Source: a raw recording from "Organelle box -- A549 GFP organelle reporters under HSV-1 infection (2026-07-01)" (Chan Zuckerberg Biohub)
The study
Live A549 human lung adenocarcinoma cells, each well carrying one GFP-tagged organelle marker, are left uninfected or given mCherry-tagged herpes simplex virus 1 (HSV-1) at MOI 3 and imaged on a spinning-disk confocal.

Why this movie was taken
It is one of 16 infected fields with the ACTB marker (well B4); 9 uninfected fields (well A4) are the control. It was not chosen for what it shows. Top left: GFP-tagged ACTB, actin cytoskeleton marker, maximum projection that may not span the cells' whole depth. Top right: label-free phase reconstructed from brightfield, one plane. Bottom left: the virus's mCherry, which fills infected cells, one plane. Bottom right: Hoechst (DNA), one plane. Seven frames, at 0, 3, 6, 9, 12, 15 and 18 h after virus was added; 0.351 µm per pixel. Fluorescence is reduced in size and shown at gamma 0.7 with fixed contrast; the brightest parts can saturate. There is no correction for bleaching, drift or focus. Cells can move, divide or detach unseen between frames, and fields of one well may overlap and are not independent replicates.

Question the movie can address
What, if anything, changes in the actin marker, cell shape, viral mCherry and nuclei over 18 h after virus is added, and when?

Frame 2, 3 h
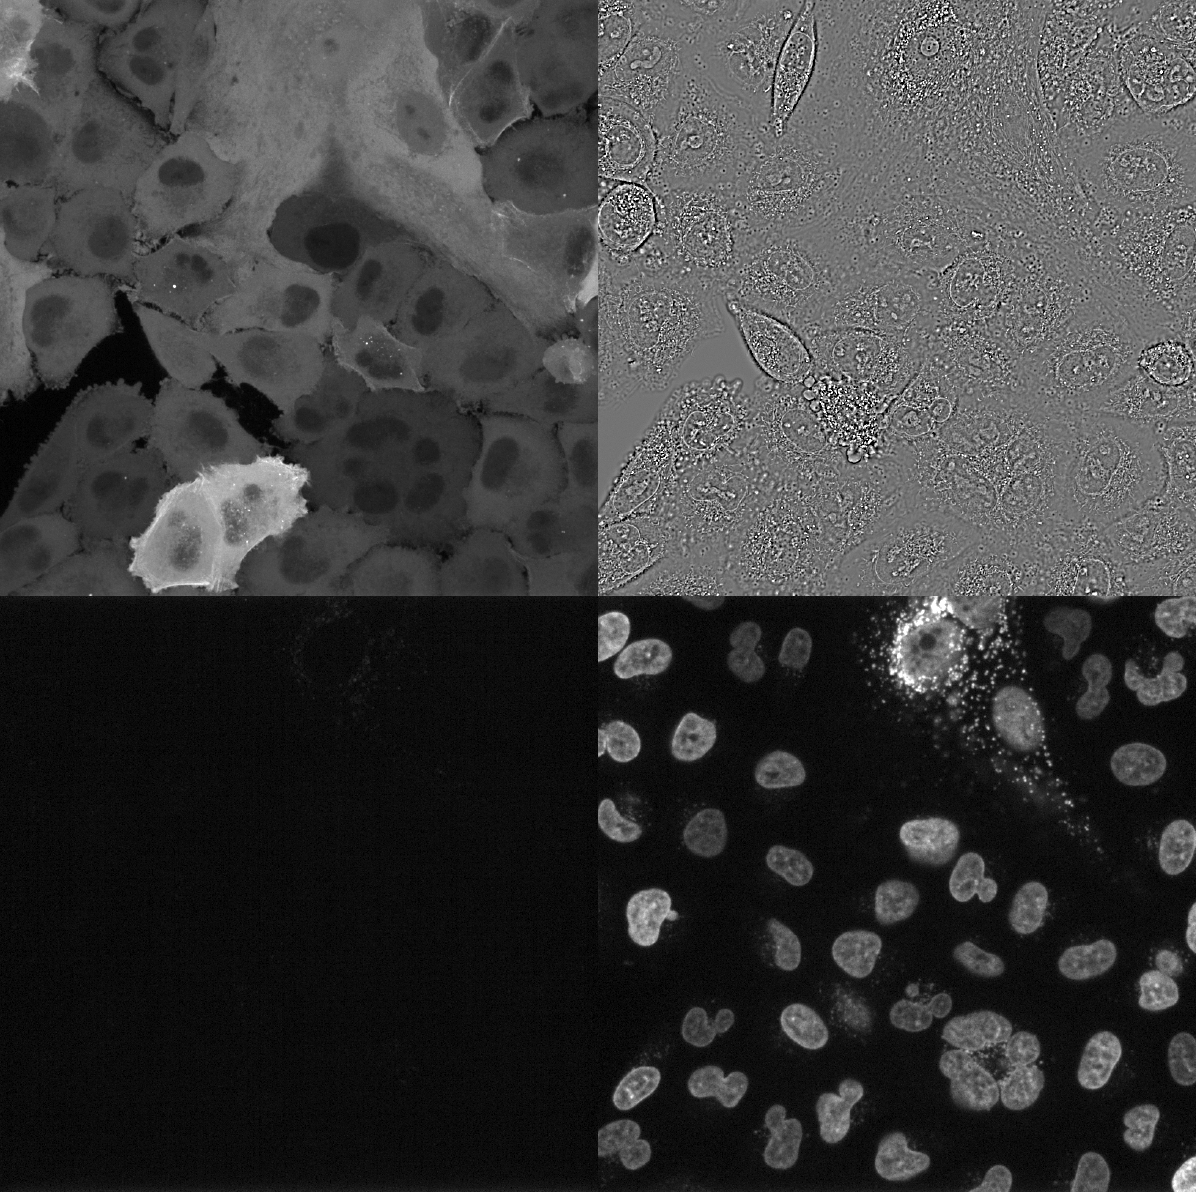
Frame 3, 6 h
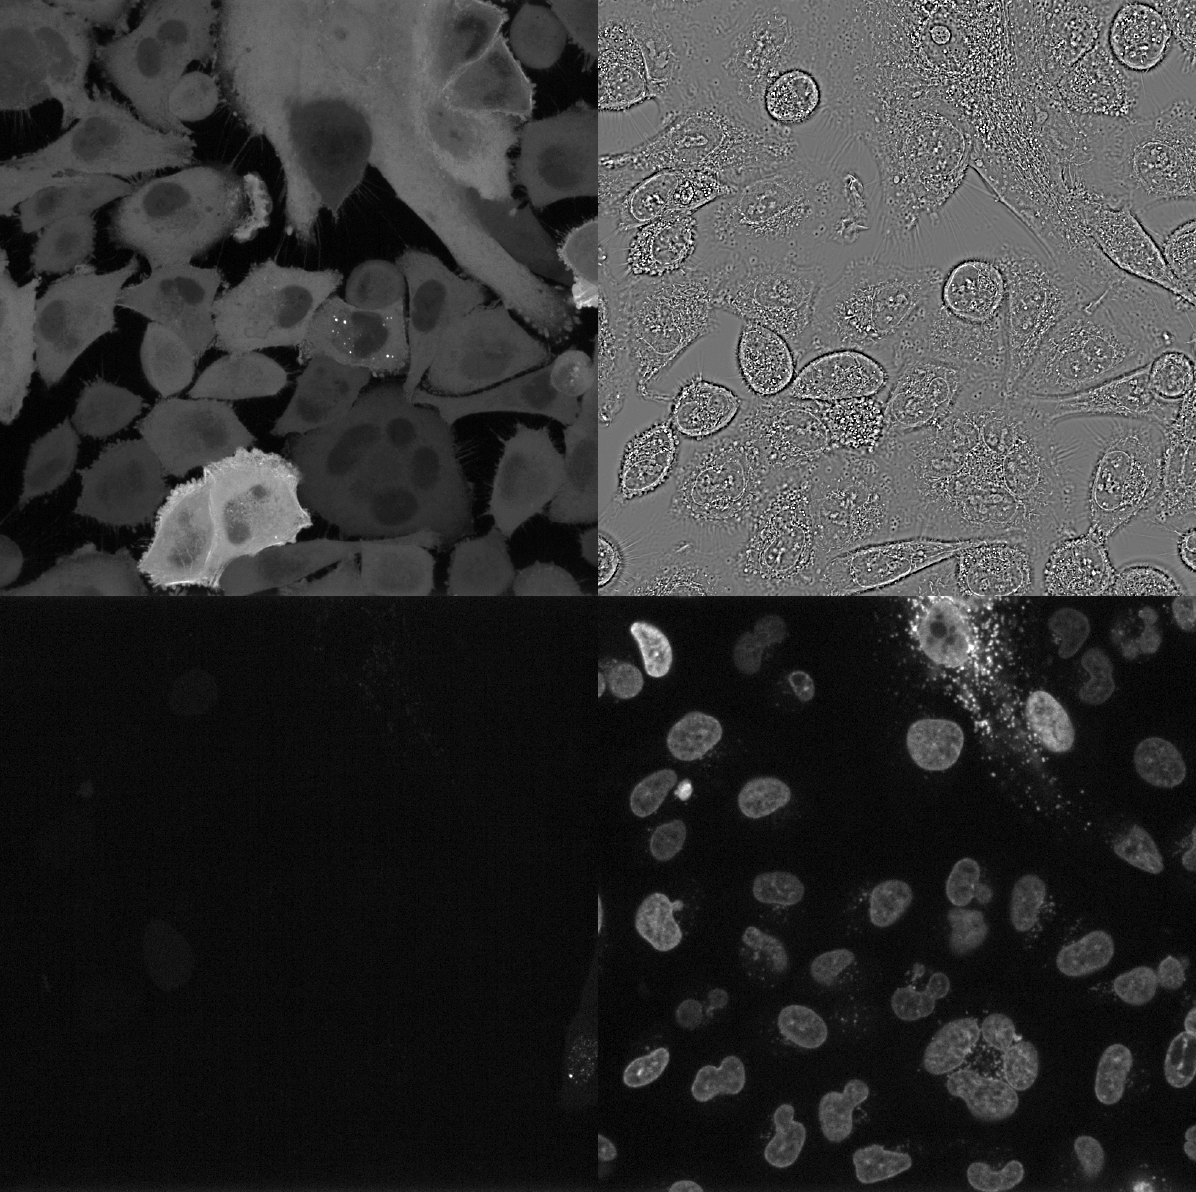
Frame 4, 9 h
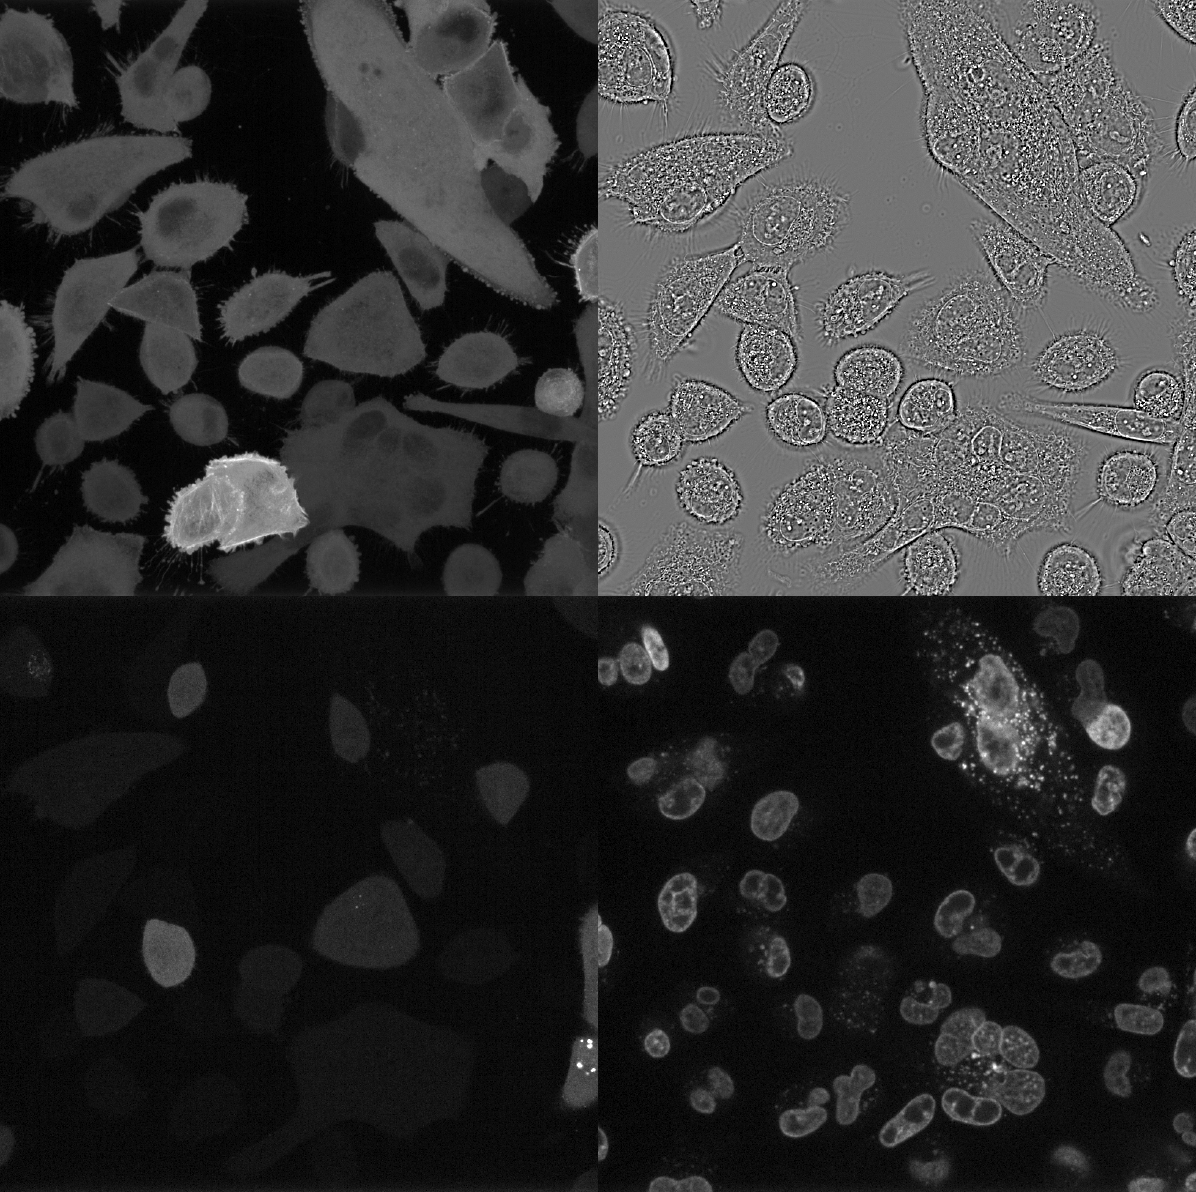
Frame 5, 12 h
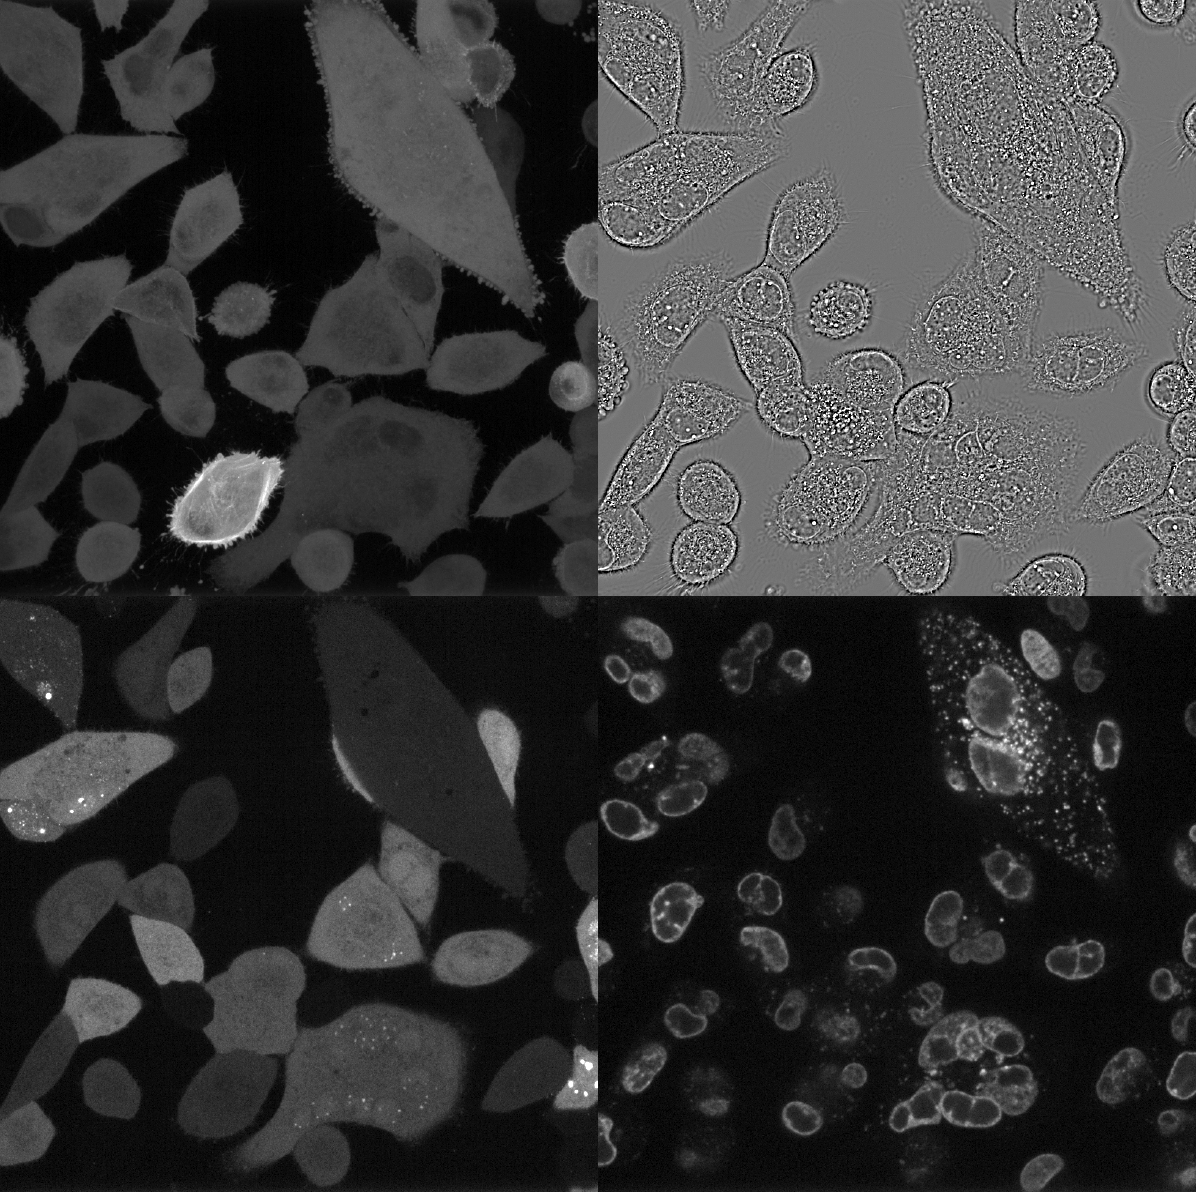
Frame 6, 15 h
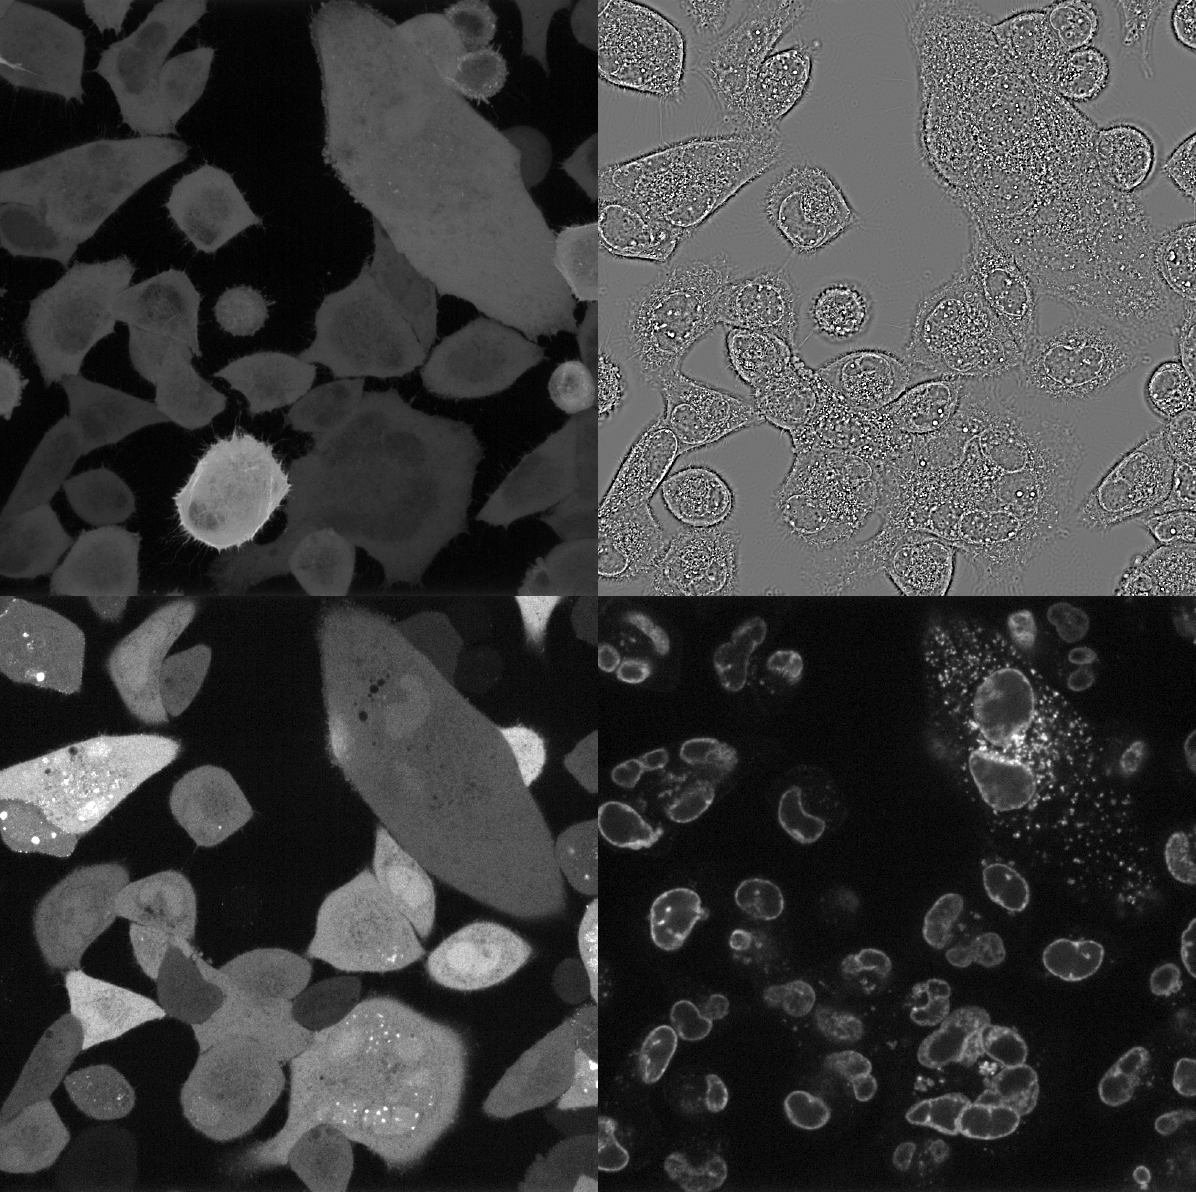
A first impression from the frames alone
Cells retract across the sheet before most show reporter, then stop retracting and partly re-spread while viral expression rises. Cover falls from about 96% at 3 h to 82% at 6 h, when only about three cells are clearly mCherry-positive, and to 59% at 9 h. Retraction then stops, and tapered ends and the giant cell's margin re-extend as mCherry climbs steeply (cover 66% by 18 h). A steadily accumulating late viral toxicity would predict shape loss that worsens with expression, so a transient early contractile or adhesion-loss signal is an attractive alternative. Uninfected fields gain cover, but one well per condition leaves an inoculum effect possible, and the reporter may lag true infection.

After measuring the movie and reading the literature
Infected cells shrink before their viral reporter shows
In one well of lung cells given herpes simplex virus, many cells pulled in their edges between 3 and 9 hours before their viral red signal could be detected (21 of 53 signal-negative tracked nuclei had lost surrounding cell cover by 6 hours, against 2 of 42 in uninfected cells), and total cover then changed little while the red signal rose several-fold.

The cause cannot be tested here: there is one inoculated well, one uninoculated well, no mock or inactivated virus, and frames 3 h apart. What can be measured is order.

Within hours of receiving HSV-1 this near-confluent A549 sheet breaks into separate, smaller cells. Cover is 96.7% at 3 h, 82.5% at 6 h, 59.8% at 9 h and 66.0% at 18 h. All four infected fields opened retract; both uninfected fields spread to about 95%. GFP is a projection with display gamma, which can hide thin edges, but a bleaching-adjusted threshold and the single-plane phase image agree. Nucleus counts argue against mass detachment.

Field averages hide faint reporter-positive cells. Against a threshold from uninfected cells, 46 of 158 nuclei are positive at 6 h and 125 of 159 at 9 h. So retraction starts while most cells are negative, but most are positive by its end. Following nuclei is more telling. Of those negative at 6 h, 21 of 53 had already lost local cover, against 2 of 42 uninfected; of those still negative at 9 h, 18 of 25 lost cover between 6 and 9 h. Among cells bright at 9 h, only 4 of 36 were still losing. Retraction thus precedes detectable mCherry in many cells and is mostly over when they are bright.

That staggered order favours each cell's own infection clock, seen through a lagging reporter. The evidence is moderate. Allowing for less cover left to lose, the order holds with two disc sizes (p=0.002, p<0.001) and fails with the largest (p=0.12). At 3-6 h, cover loss did not track mCherry at 6 h (p=0.21) and only borderline tracked mCherry at 9 h (p=0.044). Discs include neighbours and about half the nuclei could not be followed. A shared inoculum signal is less likely but not excluded.

After 9 h mCherry rises another 3.7- to 13-fold while field cover moves by -0.7 to +6.2 points, so shape loss does not scale with expression. Re-spreading is weak: only the main field gains clearly, much of it from one giant cell, yet local gains outnumber losses 33 to 12 among 103 nuclei. Whether this is spreading or cells moving together is unresolved.

Rounding and adhesion loss in alphaherpesvirus infection are well described; the nearest opened paper reports HSV-1 shape change from 8-10 h in HeLa cells, and onset of gene expression is known to vary by over 3 h between cells (abstract). The record has no paper. What remains is a modest detail: retraction before reporter, then a plateau.

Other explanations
1. Virion or inoculum signal acting on all cells before viral expression (the first reader's alternative): about 16%. For: many reporter-negative cells retract; no mock or UV-inactivated control; weak ordering at 3-6 h. Against: little loss at 0-3 h and a staggered order at 6-9 h related to reporter level (2 of 3 disc sizes after floor correction). Not excluded.
2. Factor released by early-infected cells: about 6%. For: delay, retraction of negatives. Against: same staggered order. Untestable at 3 h spacing.
3. Toxicity growing with reporter level: about 2%. Against: whole-field cover levels off while mCherry rises 3.7- to 13-fold after 9 h in display-linearised units with background (4- to 27-fold from the start-subtracted fractions).
4. Artefact (bleaching, threshold, focus, projection, detachment): about 1%. Against: relative threshold and single-plane phase agree with the GFP projection, and controls handled alike spread.
General re-spreading phase: about 15%. For: local gains outnumber losses 33 to 12 of 103. Against: whole-field change -0.7 to +1.2 points in three of four fields.

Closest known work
Nearest: PMC6249643 (opened, passages): HeLa, HSV-1-GFP (CMV promoter), MOI 10, CPE from 8-10 h and surface roughening at 16 h. Same: early shape change in live HSV-1-infected cells. Differs: other cells, 'at least 10 cells' per point, no order against each cell's reporter onset. It reports contraction and recovery for vaccinia and says HSV did not show volume oscillation. Left as new: many A549 cells retract while reporter-negative, and cover then levels off.
PMC5381265 (opened, passages): feline alphaherpesvirus 1 in CRFK; impedance falls with rounding, earlier at higher MOI, mock rises; cell size decreased in the first 4 h. Same direction; different virus, population signal.
PMC5215335 (opened, passages): HSV-1 pUL7-pUL51 stabilises focal adhesions; mutants round up faster. A candidate for the plateau, untested here.
PMC10317221 (opened, passages): rounding is classical HSV-1 CPE; a VP22-null virus with late translational shutoff expresses its reporter without CPE. Separates reporter from rounding, but points to late proteins in fibroblasts, which is against a purely early cause.
PMC13431605 (opened, passages): N2A cells, F-actin up at 6 h, down at 12-24 h, linked to US3; cell area not aligned to reporter in the passages read.
PMC5676043 (opened, passages): single-cell HSV-1 reporter imaging; matched passages do not give retraction timing.
PMC5671993 (abstract only): onset of HSV-1 gene expression varies by more than 3 h between cells.

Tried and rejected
Against or null: watershed cell area versus mCherry within a frame was inconsistent (B5 at 6 h rho -0.49, p=0.002, other infected fields near zero). Cover change 3-6 h versus mCherry at 6 h was null. Floor-corrected order fails with the 60 px disc (p=0.12). Nuclear area change 3-6 h versus mCherry at 9 h was not significant in any field. In uninfected fields rounder cells tended to read higher in mCherry (rho 0.3-0.4 in three of four comparisons, none significant), so very faint positives may be geometry; the stricter threshold is also given.
Dropped: my earlier claim that the rounded cells of 6 h in B5 are where first mCherry appears. Several phase-rounded cells are visible at 6 h and only about two of them are clearly red, which supports rounding before reporter instead. Also dropped: saying re-spreading is confined to the giant cell (33/103 local gains), and a '4- to 13-fold' figure (3.7- to 13-fold). Group sizes in a check add to 86, not 85, because one cell is positive at 6 h and negative at 9 h.
First background correction gave 19% false positives in B5 at 0 h; after correction 4/47 remain at 0 h. Hoechst rim-to-core ratio was unusable because control A5 drifted too; the giant-cell box was inconclusive.

